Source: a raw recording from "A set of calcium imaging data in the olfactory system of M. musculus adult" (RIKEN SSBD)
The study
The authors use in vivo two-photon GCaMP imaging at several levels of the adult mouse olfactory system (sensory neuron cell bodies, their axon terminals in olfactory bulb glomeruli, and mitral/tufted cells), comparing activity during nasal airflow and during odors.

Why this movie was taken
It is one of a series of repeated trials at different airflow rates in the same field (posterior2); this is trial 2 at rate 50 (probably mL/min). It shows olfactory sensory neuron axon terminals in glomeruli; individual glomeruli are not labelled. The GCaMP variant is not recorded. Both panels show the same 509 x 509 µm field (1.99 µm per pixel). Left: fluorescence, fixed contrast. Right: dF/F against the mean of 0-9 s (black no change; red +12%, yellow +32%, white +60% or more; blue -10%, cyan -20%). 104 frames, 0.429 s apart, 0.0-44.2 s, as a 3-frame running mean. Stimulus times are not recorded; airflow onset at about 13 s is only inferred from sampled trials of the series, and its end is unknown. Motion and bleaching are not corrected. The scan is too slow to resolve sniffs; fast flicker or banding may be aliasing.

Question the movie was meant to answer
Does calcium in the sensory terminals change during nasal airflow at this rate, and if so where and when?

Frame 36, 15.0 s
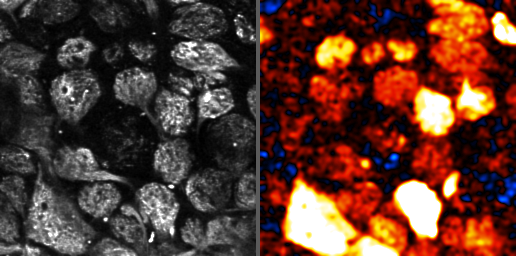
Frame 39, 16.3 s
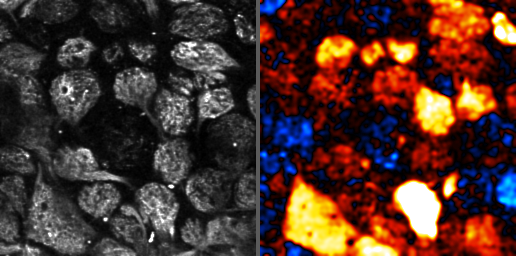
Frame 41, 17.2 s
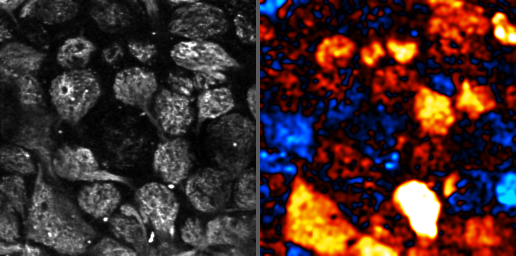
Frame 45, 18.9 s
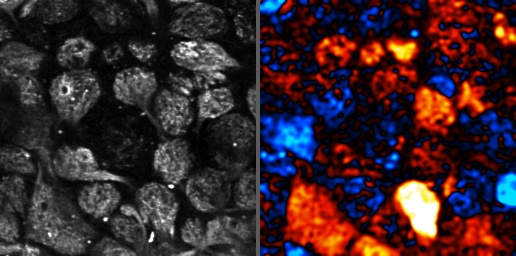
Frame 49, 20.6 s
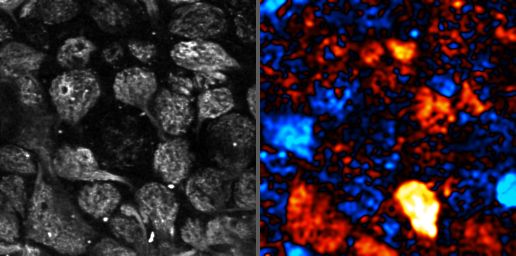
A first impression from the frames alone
Airflow-locked drop in terminal calcium in two specific territories. Frames: both territories fall with fairly sharp outlines while other glomeruli rise. The right-edge dip is already visible at 15.0 s and the left patch's at 16.3 s. Both reach about 20% below baseline or more by 22-25 s and ease from about 26 s. The notes say the dips recur in repeat trials. Known: such a drop requires resting calcium that can be lowered. Inference: flow may reduce tonic firing, perhaps by washing out ambient odor that these receptors were detecting or by reducing breathing-driven stimulation, or it may recruit presynaptic inhibition. A bidirectional terminal code for airflow would be more interesting than a one-sided excitatory one.

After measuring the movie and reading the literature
Nasal airflow dims some smell-nerve terminals
When air flows through a mouse's nose, several clusters of smell-nerve endings brighten, but one cluster at the field's right edge dims and then recovers in all six movies examined, and a second patch at the left does so clearly in five of six and only faintly at the highest flow.

Missing first: no zero-flow movie, no calcium-insensitive channel, no receptor block and no raw files were available, so the cause of these dips is untested.

Sensory axon terminals usually report a stimulus by a rise in calcium. Here one glomerulus rises steeply at about 13.3 s and steps down from about 23.5 s, marking the probable flow period. Two territories go the other way. The right-edge glomerulus falls from about 15 s and the left patch from about 16 s; both stay low until about 25-26 s and recover slowly, not quite fully. The color scale puts the left at nearly -20% and the right at about -20% or more; the gray panel gives about -32 and -35% but its black level inflates fractions. Two smaller patches at the field's edges behave alike. No blob this deep occurs before onset or at the end.

Lateral shift is under a quarter pixel. Texture in each patch is kept (r 0.93-0.94) while its contrast shrinks to 0.62 and 0.55, a measure a constant offset cannot alter; small bright puncta hardly change. Against the local ring the dip is still about 31-34% in gray units, and no pixel in either core is saturated. Defocus or blood would hardly dim whole glomeruli and spare their surroundings, though the shallow dips of about 10% elsewhere may be partly vascular or inhibitory.

The right-edge dip repeats in 5 of 5 other movies. The left one is clear in 4 of 5 and only -6.5% at rate 300. The two thus differ with rate, which speaks against one common cause; but each higher rate was sampled once and resting levels drift across the series. The left patch also rises briefly first, so excited and suppressed terminals may overlap there.

The fall relaxes in about 2-3 s, like one excited glomerulus after flow ends. Loss of tonic calcium entry is the natural reading, and resting activity that can be lowered is known (PMC13116878). Washout of odor, an inhibitory trace in the air, and presynaptic inhibition by active neighbours all remain.

The nearest paper I opened, PMC6768483, reports mild average suppression of dorsal sensory glomeruli by pressure changes outside the nose. What is left as new is a sustained drop in particular glomeruli of one field during nasal flow. The likely source, Iwata et al. 2017, could not be read and may show these traces. The observation stands for this field, probably one animal; 'bidirectional code for airflow' is a hypothesis.

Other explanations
1) Presynaptic inhibition from excited glomeruli (GABA-B/D2), about 30%. For: dips follow the excitatory rise at 13.3 s by about 1-3 s, and shallow dips occur elsewhere; the right dip deepens slightly at 200-300, where late excitation is larger. Against: discrete location; the left dip is smallest at 300; presynaptic inhibition has been found largely within a glomerulus (cited in PMC7335155). 
2) Blood absorption, about 10% as main cause; may underlie the shallow field-wide dip. Against: sharp glomerular outlines, rings -1 to -12%. No vessel measurement was made. 
3) Defocus or axial motion, under 5%: drift up to 0.24 px in all six, texture kept, puncta steady. Axial position itself was not recorded. 
4) pH or other non-calcium effect on GCaMP, about 5%, not excluded. 
5) Calcium still decaying from an earlier trial, under 5%: flat baseline, time-locked fall. 
6) Bleaching, under 2%: the signal recovers. 
7) For the left patch, overlap of excited and suppressed terminals (it rises +11% first) could make its dip look weaker at high flow; open.

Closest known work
NEAREST: PMC6768483, opened: sensory-neuron GCaMP6f in mouse, clean air and vacuum at several rates; the dorsal bulb 'only shows mild response suppression'. Same: reduced sensory-terminal signal with flow or pressure change. Differs: mean z-scores of breathing responses with flow outside the nose. Left as new: a sustained fall of resting signal in identified glomeruli while neighbours rise, repeated over trials. 
PMC13116878, opened: resting glomerular map depends on sensory firing and airflow; nostril plug lowers it to 0.78; clean air has no net effect, single glomeruli go slightly up or down. Differs: mixed cell types, opposite manipulation, minutes. 
PMC7335155, opened: odor antagonism in sensory neurons, inhibitory odor responses seen more easily in glomeruli. Differs: odors. 
PMC6597857, opened: clean-air inhalation suppresses some tufted/mitral cells; downstream. 
PMC3027679, opened: rat mitral/tufted units under controlled nasal flow; downstream. 
PMC5676773, opening only: odor inhibition of Drosophila sensory neurons through reduced constitutive receptor activity.

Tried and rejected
Rejected as main causes after measurement: lateral motion, defocus, bleaching, noise, saturation. 
Raw-data handling: the 3-frame mean could shift timing by about 0.4 s but cannot make a 10 s dip; display scaling changes its size, not its sign, since the color and gray panels agree. The supplied files are two-panel renderings, not raw data. 
Results against my reading: the left dip nearly vanishes in 300_3; left patch rises first; shallow dips of about 10% elsewhere and ring dips up to -12%, so part is not specific; in 100_1 the ring-subtracted left trace crosses its -4 SD line at 12.4 s, before the inferred onset, so that threshold is too lenient there; recovery is incomplete in the main movie; my claim that the first reader underestimated the dip came from inflated gray values and is dropped. 
A search on presynaptic inhibition could not run.

